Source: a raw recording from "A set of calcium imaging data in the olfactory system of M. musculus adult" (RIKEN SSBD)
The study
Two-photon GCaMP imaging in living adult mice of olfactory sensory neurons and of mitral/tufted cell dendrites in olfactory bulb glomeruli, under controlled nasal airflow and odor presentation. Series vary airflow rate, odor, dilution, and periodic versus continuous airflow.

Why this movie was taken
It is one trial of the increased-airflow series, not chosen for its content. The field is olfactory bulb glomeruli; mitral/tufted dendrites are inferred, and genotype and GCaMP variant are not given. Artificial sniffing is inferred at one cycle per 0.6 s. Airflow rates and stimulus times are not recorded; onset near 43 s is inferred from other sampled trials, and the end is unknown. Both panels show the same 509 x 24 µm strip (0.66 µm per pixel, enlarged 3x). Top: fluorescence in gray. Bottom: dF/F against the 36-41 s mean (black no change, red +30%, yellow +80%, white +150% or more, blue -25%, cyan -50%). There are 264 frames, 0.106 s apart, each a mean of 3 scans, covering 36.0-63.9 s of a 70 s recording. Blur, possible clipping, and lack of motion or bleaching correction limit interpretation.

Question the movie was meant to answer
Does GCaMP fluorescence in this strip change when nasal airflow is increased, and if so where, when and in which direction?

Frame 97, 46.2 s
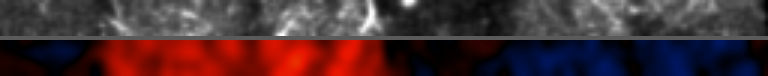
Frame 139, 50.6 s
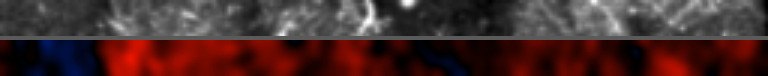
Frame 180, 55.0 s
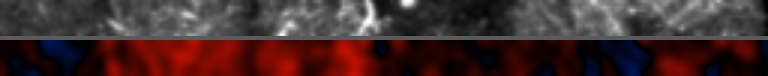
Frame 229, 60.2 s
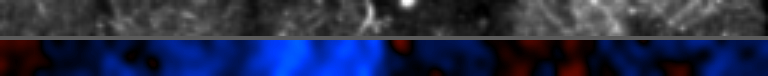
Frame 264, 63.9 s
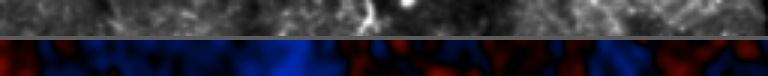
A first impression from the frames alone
Abrupt post-response calcium undershoot that does not scale with the earlier gain between regions. Seen: near 55.4 s the rhythm weakens, and within about 1 s most glomeruli sit below their pre-stimulus mean. The region beside the branching process falls about 20% below and stays low. The neighbour with an equal or larger earlier gain falls less, and glomeruli that barely gained also fall. Inference: an offset event probably occurs here. The start is about 12.0 s after the 43.4 s onset, close to 20 cycles of 0.6 s, which would suit a timed airflow step, but the offset is unrecorded. Tufts may then report flow relative to recent flow, because sensory axons or their release sites remain adapted when baseline airflow returns, with extra local inhibition in one region. A focus change is the main rival.

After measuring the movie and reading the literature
Smell-center signals dip after extra airflow ends
In a single recording from a mouse's smell center, calcium signals rose when nasal airflow had presumably increased, and 12 seconds later 6 of 8 measured regions dropped below their starting level for about 8 seconds, with the deepest drop beside, not in, the region that had brightened most.

The tests that would settle the cause cannot be run: there is no airflow log, repeat trial, sensory-axon imaging, calcium-insensitive label or depth stack. What follows is one trial in one strip.

Olfactory bulb glomeruli respond to moving air as well as to odor. Here two neighbouring regions brightened strongly at 43.4 s and then adapted. The reader reported that near 55.4 s most of the field fell below its starting level, unevenly. The pixels confirm this for 6 of 8 regions and 17 of 21 tiles. The far-left region does not fall, and the left edge of the first responder is mixed. Sniff peaks step down at 55.40 s, 12.0 s after the first raised peak. Twenty sniffs is a suggestive round number, but a whole number of sniffs is nearly automatic in sniff-locked signals.

The dip is unequal. The left responder gained 0.40 and fell to -0.107; the region beside the branching process gained 0.31-0.39 and fell to -0.18; the far-right region gained 0.05 and fell to -0.10. The ratio of dip to gain differs about twofold between the responders in both panels. Across all 21 tiles a weak trend with gain remains, so independence from gain is claimed only for these contrasts. In the three right-hand regions about 40% of the dip is a slow fall already under way.

Averaging and display processing do not create the dip: both panels agree. Measured in-plane drift predicts changes of 2% or less in the six regions, against gray-panel dips of 8-30%. Sharpness is largely kept and a bright spot's core does not dim. Structure does change somewhat in two regions, and a depth shift remains possible. The excerpt ends before recovery; two regions jump upward in the last two frames.

The interpretation is partly supported. Adaptation is seen, and the responders' undershoot is not their decay continued. Simple linear adaptation, however, fits neither responder nor the far right, so unequal inhibition or airflow dependence would be needed; neither was tested, nor was the axonal site. The strongest rival is lower flow after the step than before it, which reduces firing in rats without odor (PMC3027679).

The nearest work opened is PMC13066794, which reports post-odor suppression in the same kind of dendrites. What is left as new is the inferred airflow stimulus and the dip in weak gainers. The source paper could not be read and may already show it. I judge this a real single-trial event and a probable new case of a known after-response.

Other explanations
1. Flow after the step was lower than before it; about 25-30%. For: reduced sniff peaks, no recovery in R2/R3, dip in weak gainers; lower odorless flow lowers rat M/T firing (41 to 24 Hz; PMC3027679). Weak support only from pre-step sniff amplitude: rho -0.55 over 25 tiles but -0.37, p 0.10 once gap and spot are excluded. Against: R6 partly recovers, R1 spared. Needs the flow log.
2. Focus or tissue shift triggered by the pressure change; about 10%. For: drift of 0.5-0.8 µm, a further 0.2-0.3 µm on the right at 56 s, altered structure in R5 (slope 0.69, intercept +18) and R2a. Against: measured in-plane drift applied to the baseline image predicts only -0.007 to +0.020 in R3-R6 and about -0.01 to -0.02 in R2b, against observed gray dips of -0.08 to -0.30; sharpness largely kept (R3-R6); bright-spot core not dimmed. Depth was not measured.
3. Bleaching or slow run-down: cannot make the step, but a slow decline may supply part of the dip in R4-R6; <5% as the whole cause.
4. Haemodynamic absorption or GCaMP pH effects: about 5% alone; might add to the sustained part.
5. Coincident spontaneous or brain-state change: about 5%. R1 and R2a do fluctuate, including a rise at 57-60 s; against it, the six regions shift at most 0.028 within baseline.

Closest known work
NEAREST: PMC13066794 (opened in part): mouse M/T glomerular dendrites, two-photon GCaMP6f; ON-responding glomeruli are suppressed after odor offset, and OFF population vectors are anticorrelated with ON. Same: post-stimulus suppression lasting seconds in the same kind of structure. Left as new: inferred airflow instead of odor, controlled sniffing, a dip also in weak gainers; one trial only.
PMC3027679 (opened in part): rat, odorless nasal flow; M/T firing lower at low flow, high and basal not significantly different. No return-step undershoot in the passages read.
PMC13116878 (opened in part): glomerulus-specific basal calcium depends partly on nasal airflow; nose plug, not a step.
PMC6397952 (opened in part): M/T signalling of odor concentration steps up or down, total airflow constant.
PMC4585128 (opened in part): habituation after 30 s odor from reduced peripheral input; no baseline undershoot in the passages read.
PMC7378796 (opened in part): sniff-locking, cites Iwata 2017. PMC3610170 (opened in part): habituating sniff-by-sniff M/T responses.
Iwata 2017: not opened.

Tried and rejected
Lateral drift as the cause: image-shift prediction far too small; dip remains when position is back at its 53-55 s value. Focus blur as main cause: sharpness largely kept, spot core not dimmed, but depth not excluded, least in R5 and R2a. Panel processing: the dF/F panel (4 µm blur, fixed colors, offset not subtracted) and the gray panel agree in direction and ratio. Three-scan averaging limits timing to about 0.1 s and cannot make an 8 s dip. The 36-41 s reference is short, but 17 of 21 tiles also lie >3 SD below the cycles up to 43.2 s. The excerpt ends at 63.9 of 70 s, so recovery is cut off. Rhythm loss: frequency kept. Simple linear adaptation: does not fit. 'Exactly 20 cycles' as strong evidence: withdrawn, whole cycles are nearly automatic. Sniff-amplitude relation: weakened. Ten searches found no post-airflow undershoot in M/T glomeruli. The bright spot is an improvised reference (clipped in gray, calcium sensitivity unknown).

